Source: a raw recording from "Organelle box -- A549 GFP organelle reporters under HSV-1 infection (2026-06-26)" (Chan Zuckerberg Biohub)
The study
Live A549 human lung adenocarcinoma cells, each well carrying one GFP-tagged organelle marker, are filmed uninfected or infected with mCherry-tagged herpes simplex virus 1 at MOI 3, on a spinning-disk confocal.

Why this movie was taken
It is one of 9 uninfected control fields for the NPM1 (nucleolus) marker, to compare with 32 infected fields from two other wells. Nobody chose it for what it shows, so it may be uneventful. Four panels show one field: top left, NPM1-GFP, a maximum projection that may not span the cells' whole depth; top right, label-free phase, reconstructed from brightfield, one plane; bottom left, the virus's mCherry channel, one plane (no virus was added to this well); bottom right, Hoechst (DNA), one plane. Seven frames, at 0, 3, 6, 9, 12, 15 and 18 h after virus was added to the infected wells. 0.352 µm per pixel. Fluorescence is reduced in size, with fixed contrast and gamma 0.7; the brightest parts can saturate. Bleaching, drift and focus are not corrected. Cells can move, divide or detach unseen between frames.

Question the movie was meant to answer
Without virus, how do the NPM1-GFP signal, nuclei, cell shape and cell number behave over 18 h, as a baseline for the infected wells?

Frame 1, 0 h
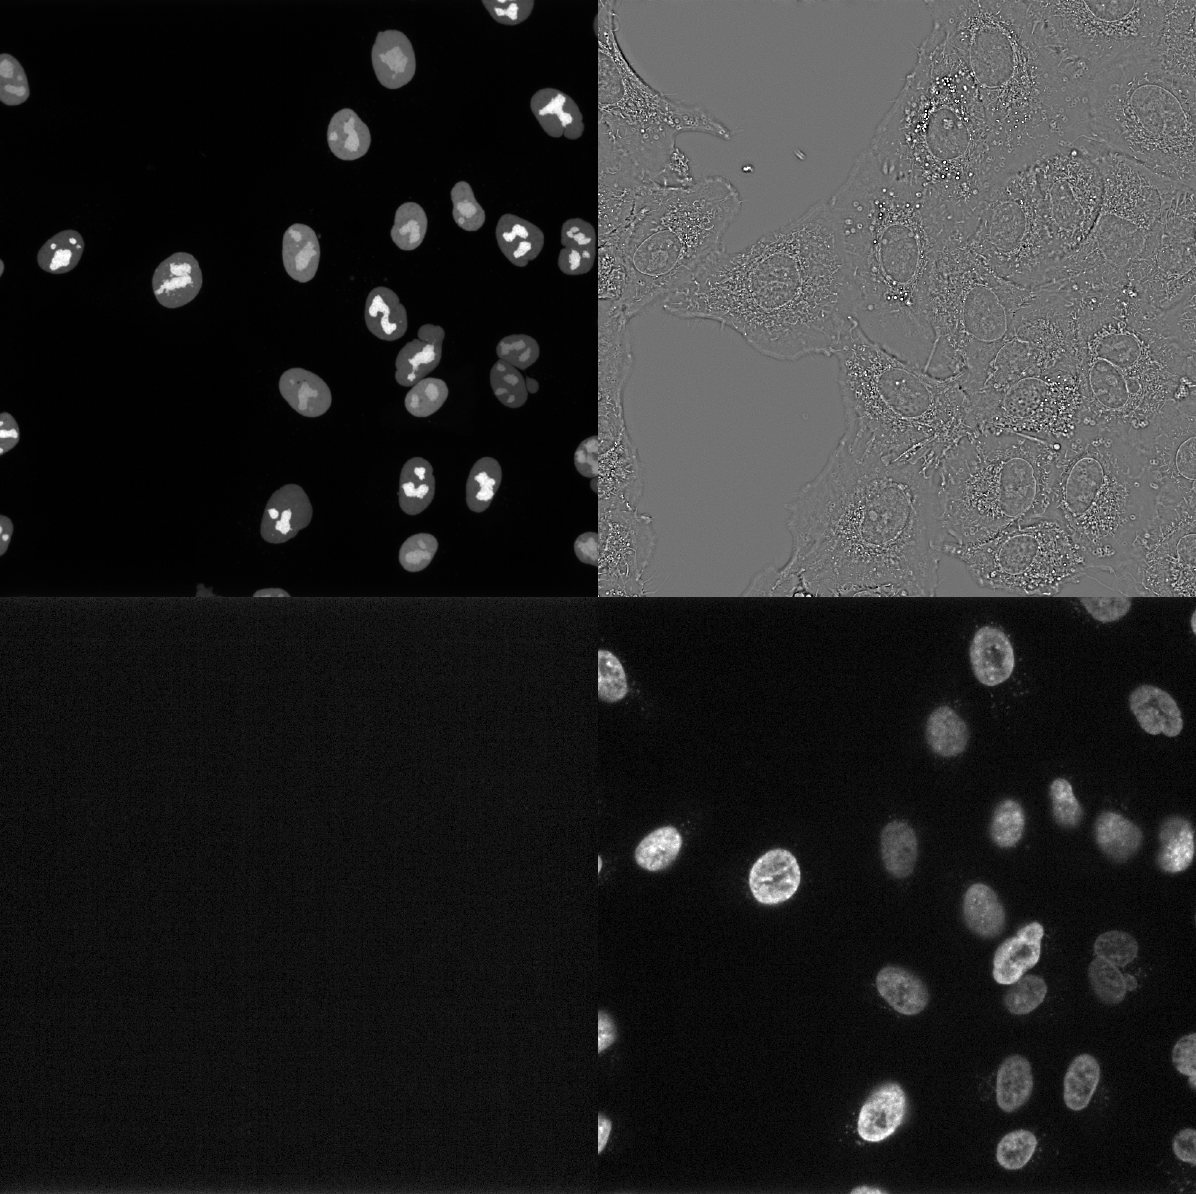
These A549 cells carry NPM1-GFP, a tag on nucleophosmin, the abundant pentameric protein that helps build the nucleolus's outer granular layer, where ribosomal subunits are assembled. From other work, NPM1 is held in the nucleolus by binding rRNA and arginine-rich proteins (PMC4786410). Its distribution therefore reports nucleolar state, and herpes simplex is known to disperse NPM1 from nucleoli (PMC3019417) and push chromatin to the nuclear edge. This uninfected field shows how much change occurs without virus.

The cells are in interphase as far as the frame shows: spread, granular cytoplasm, intact oval nuclei, and an incomplete monolayer with thin margins bordering open space, about a quarter of the field. The mCherry channel shows no signal above background. Every clearly visible nucleus concentrates NPM1 in one to several irregular, often lobed nucleoli, typical of cells making ribosomes. One weak-nucleolus, vesicle-rich cell also holds faint cytoplasmic NPM1; its nucleus is small, so it may have divided recently.

The cells already differ. Nucleoli are roughly four to five times brighter than the nucleoplasm in some cells but only about 1.8 times in others, whose nucleoplasm is brighter. Average nuclear signal is similar, so NPM1 probably partitions differently, perhaps with cell-cycle stage, nucleolar stress or clone. Several nuclei are lobed, and one closely apposed pair bears a small bleb or micronucleus, consistent with this cancer line's unstable genome rather than infection.

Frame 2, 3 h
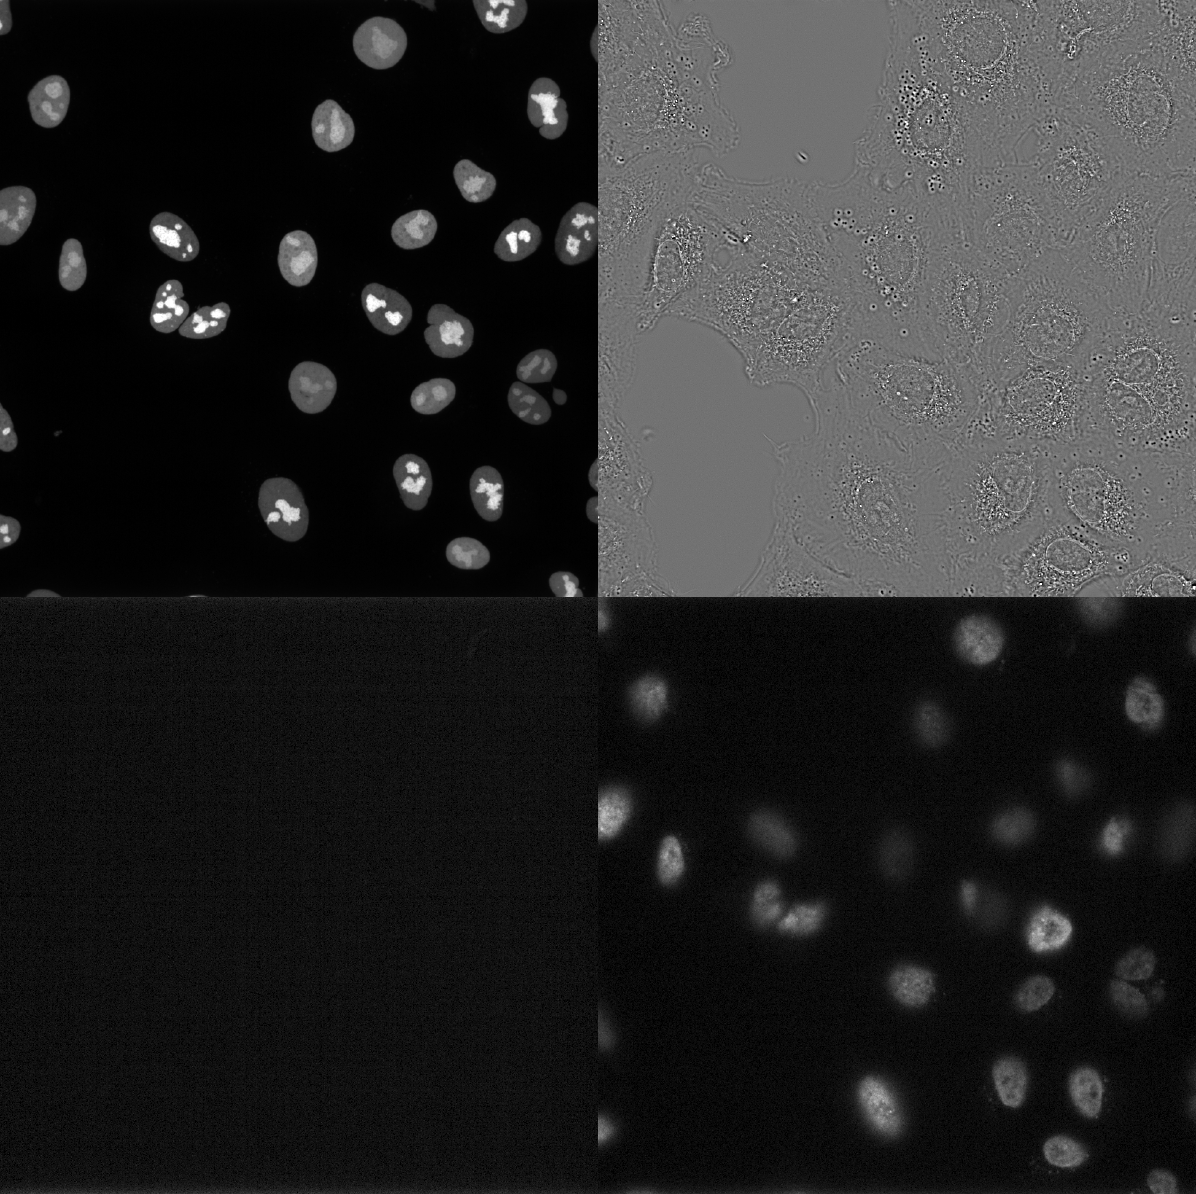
The cells keep cycling and moving without virus. One probably divided during these 3 h: the large, Hoechst-bright nucleus by the open space is gone, and two smaller apposed nuclei lie close to its position. Each holds several separate NPM1 bodies, as expected in early G1, when nucleoli reassemble around multiple rDNA clusters before fusing. Mitosis itself was missed, so this is an inference. Another bright cell has apparently migrated about 40 µm to lie beside the pair, while cells from the field's edge have spread inward, shrinking the open space from about 24% to 16% of the field.

Where nuclei can be followed, bright and weak nucleolar types mostly persist, and both presumed daughters are bright. That weakens my earlier cell-cycle or stress explanation and favours a stable, perhaps heritable difference. Two weak-type nuclei nevertheless lose some nucleolar contrast. The bleb is now a separate micronucleus containing NPM1 and DNA, beside two nuclei that seem to share one cell.

mCherry stays at background in the cells; a barely detectable sliver near the upper edge lies on debris and is probably autofluorescence. The Hoechst blur is probably focus, not chromatin change.

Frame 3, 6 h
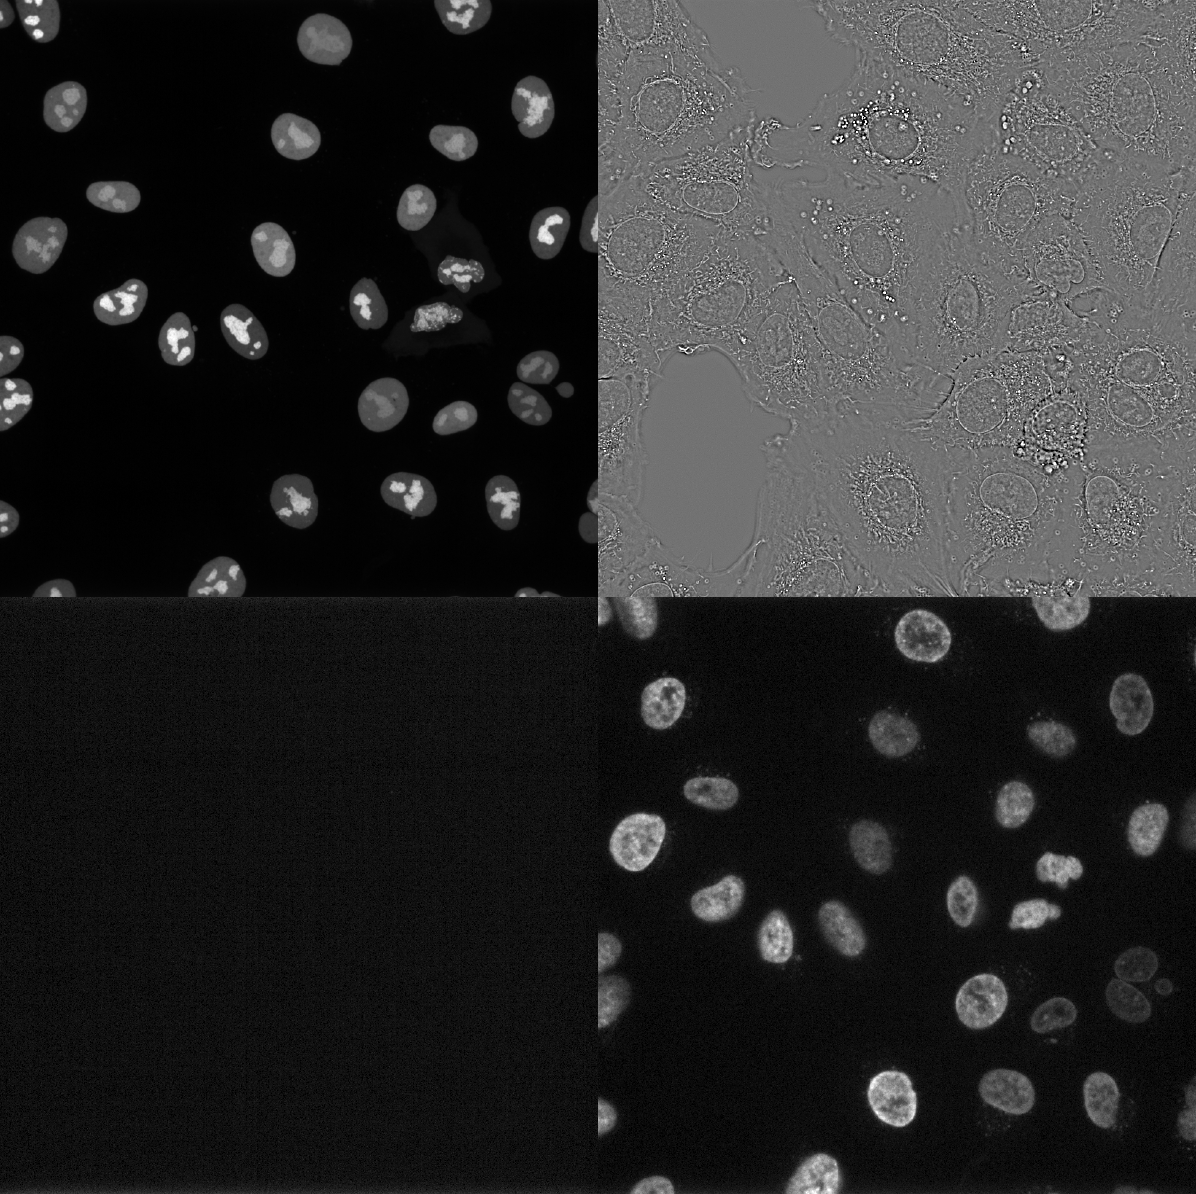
Another cell has just divided without virus, and its daughters are rebuilding nucleoli. In the middle of the field, the lobed, Hoechst-bright nucleus seen at 3 h is probably the mother: it is gone, and two small, compact, crumpled nuclei lie near its former place. Both daughters have faint NPM1 throughout the cytoplasm, unlike their interphase neighbours, and their nuclei contain ragged NPM1 masses with scattered fine specks. This fits telophase or early G1. In other cells, CDK1 phosphorylation releases NPM1 as nucleoli disassemble in mitosis; it is then reimported and passes through prenucleolar bodies, which the specks probably are.

The presumed daughters from 3 h have separated, and their nucleoli are now fewer and larger, supporting the earlier division and suggesting fusion. The neighbour with one large and two small nucleoli has apparently crawled past them.

Other traceable nuclei keep their nucleolar type, and cells have narrowed the gaps. Sharp interphase chromatin supports defocus at 3 h; mCherry remains at background.

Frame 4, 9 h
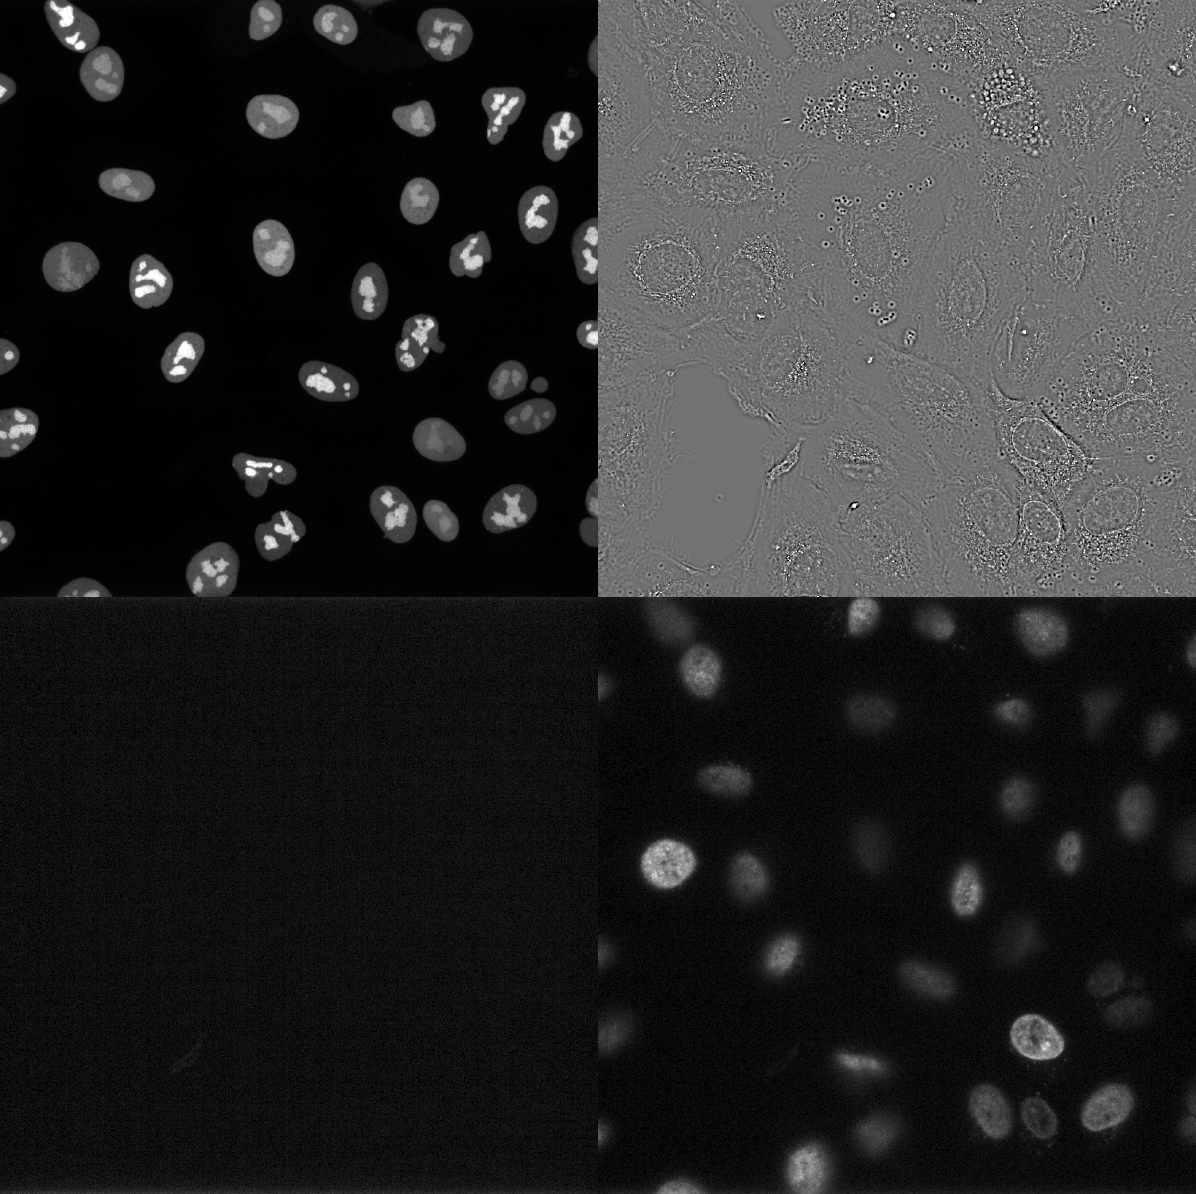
Proliferation continues without virus, and the new daughters are completing nuclear and nucleolar rebuilding. The pair from 6 h has cleared its cytoplasmic NPM1, and its ragged masses and specks have consolidated into fewer, denser nucleoli, which supports reimport followed by prenucleolar-body fusion. Both nuclei remain lobed, one with a bleb, so recovery of nuclear shape lags, perhaps because of uneven chromosome segregation.

Up to three more divisions were probably missed. The Hoechst-bright nucleus beside the open space is replaced by two misshapen nuclei with bright, bar-like nucleoli; near the upper edge, one weak-nucleolus and one bright-nucleolus cell each seem replaced by a pair resembling the parent, again suggesting heritable types. The weak pair still has very faint NPM1 in both cytoplasms, which fits recent division. Nucleolar contrast had fallen in all three presumed mothers from 0 to 6 h, suggesting that NPM1 loosens gradually before division.

Two weak-type cells with Hoechst-bright nuclei also have faint nucleolar NPM1. One dimmed mainly in this interval; the other has been low since 3 h, too long for prophase, so both may be in G2. Spreading cells have nearly closed the upper gap and narrowed the lower one. A faint sliver at the lower gap coincides with debris and appears in the mCherry, Hoechst and GFP channels, so it is probably autofluorescence, not virus.

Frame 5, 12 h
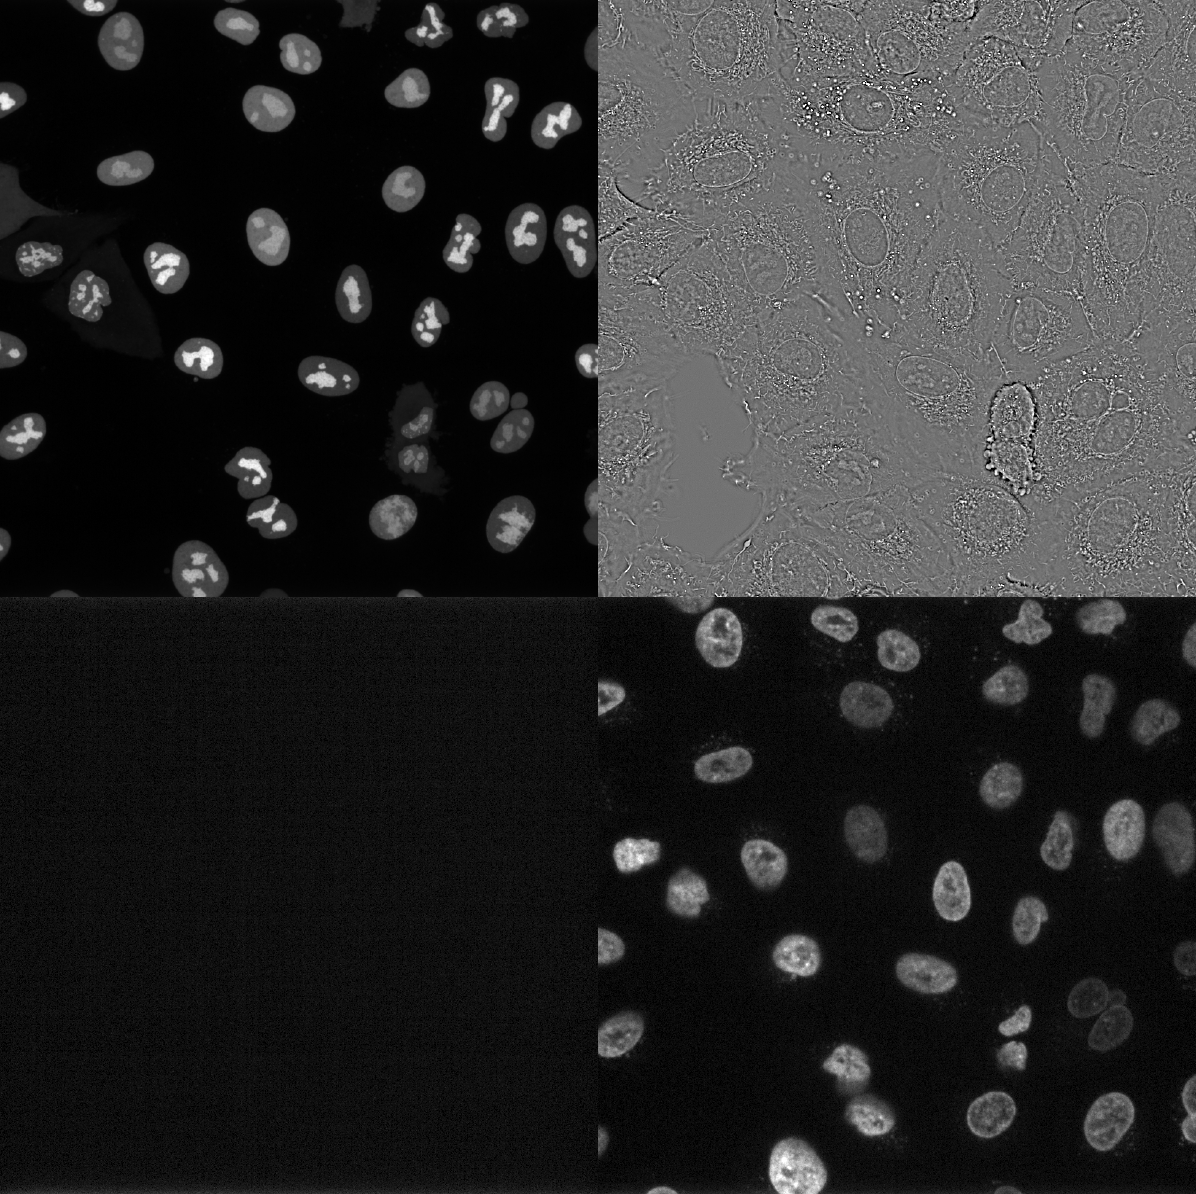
Both cells suspected of approaching mitosis have probably divided, so their faint nucleoli likely did mark preparation for division, over hours rather than only in prophase. The pair near the micronucleated cell seems the more recent: its cells remain contracted, with small, dense nuclei and NPM1 spread through the cytoplasm. The pair near the opposite edge has already respread, and its NPM1 is gathering into bright, ragged masses and specks while some remains cytoplasmic. These nucleoli are brighter than the mother's, which weakens my heritable-type idea, although assembly is unfinished. A contracted cell cut by the edge beside them has still stronger cytoplasmic NPM1, so it is probably in or just past mitosis.

A third division is likely near the top, where two misshapen nuclei replace one large nucleus whose nucleoli had been losing contrast. Below the contracted pair, one bright nucleus has turned mottled: its nucleolar signal falls from nearly four times the nucleoplasm to less than twice, as if the nucleolus is coming apart in late G2 or prophase. Its neighbour's nucleolus has become ragged. Older presumed daughters have kept consolidating nucleoli, and the pair beside the gap is rounding up its nuclei. The binucleate cell keeps its micronucleus and does not divide.

The mCherry sliver and its debris are not detectable now. Crisper Hoechst texture probably reflects better focus, not chromatin remodelling.

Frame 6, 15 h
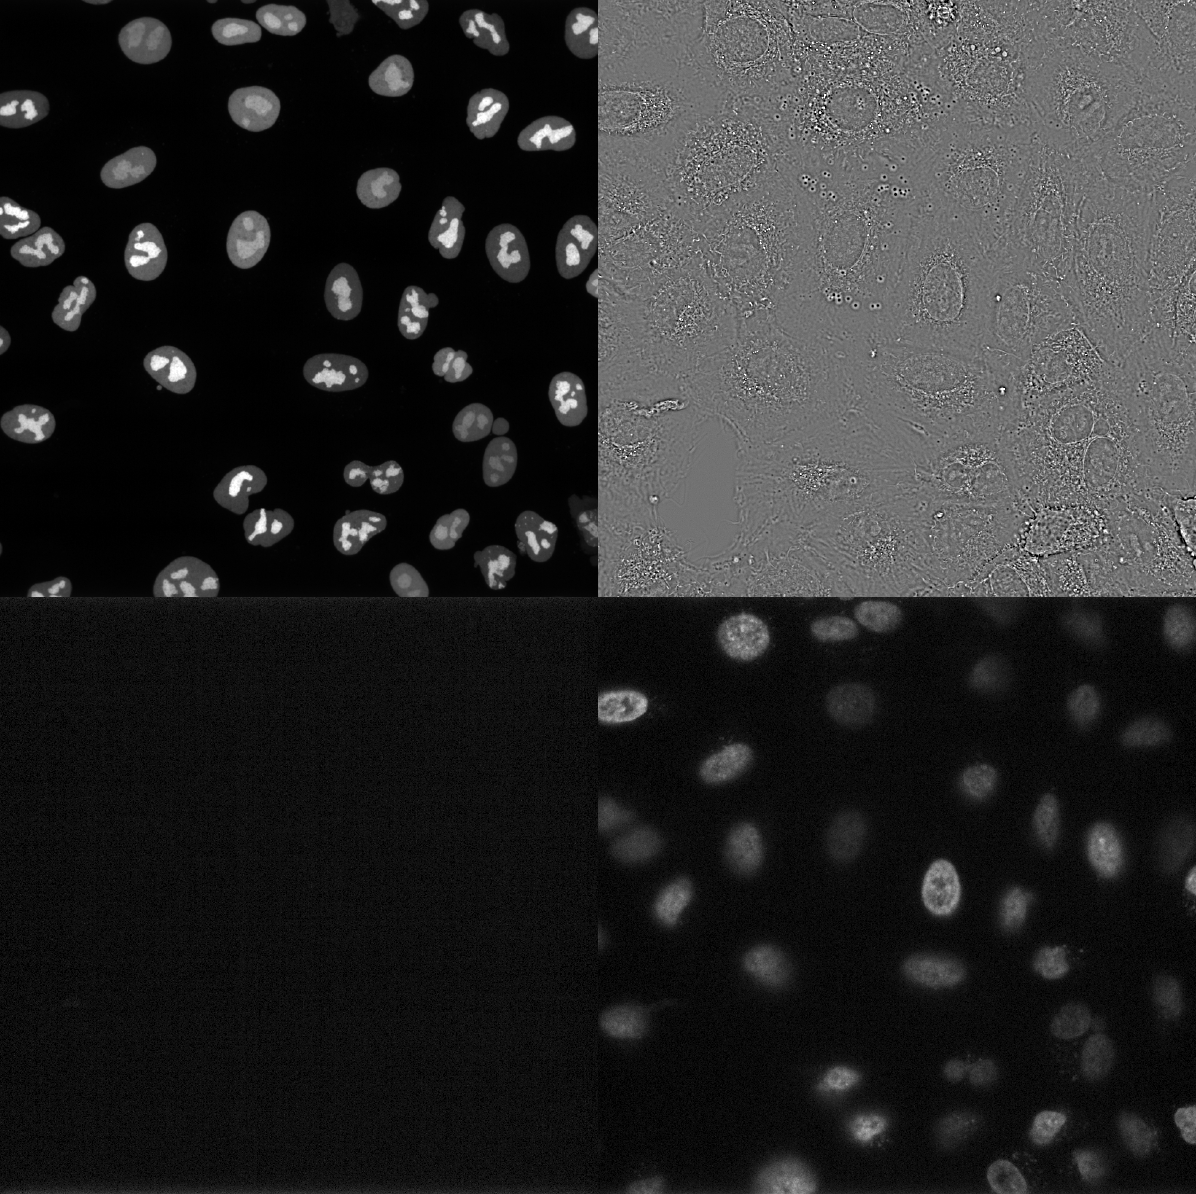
The cells keep dividing without virus, and the daughters seen at 12 h are leaving early G1. The pair near the opposite edge has cleared its cytoplasmic NPM1, and its specks have merged into fewer, solid nucleoli. The contracted pair by the micronucleated cell has separated; its daughters are probably the two small, lobed, weak-nucleolus nuclei now flanking that cell, which would mean they kept their mother's type. The lower one is in a cell that is still contracted, so respreading is uneven.

Two more divisions probably occurred nearby. The nuclei with mottled or ragged nucleoli at 12 h, presumably late G2 or prophase, are replaced by small misshapen nuclei with bright, ragged NPM1 and scattered specks. One is dumbbell-shaped, perhaps from lagging or bridged chromosomes. A cell at the edge still has cytoplasmic NPM1, so it likely divided most recently. Near the upper edge, a large weak-type nucleus has lost nucleolar contrast, as other presumed mothers did before dividing.

The binucleate cell again fails to divide, and spreading cells narrow the gap to under 2% of the field. Debris beside the gap carries a barely detectable mCherry trace, again probably autofluorescence. Blurred Hoechst is probably defocus.

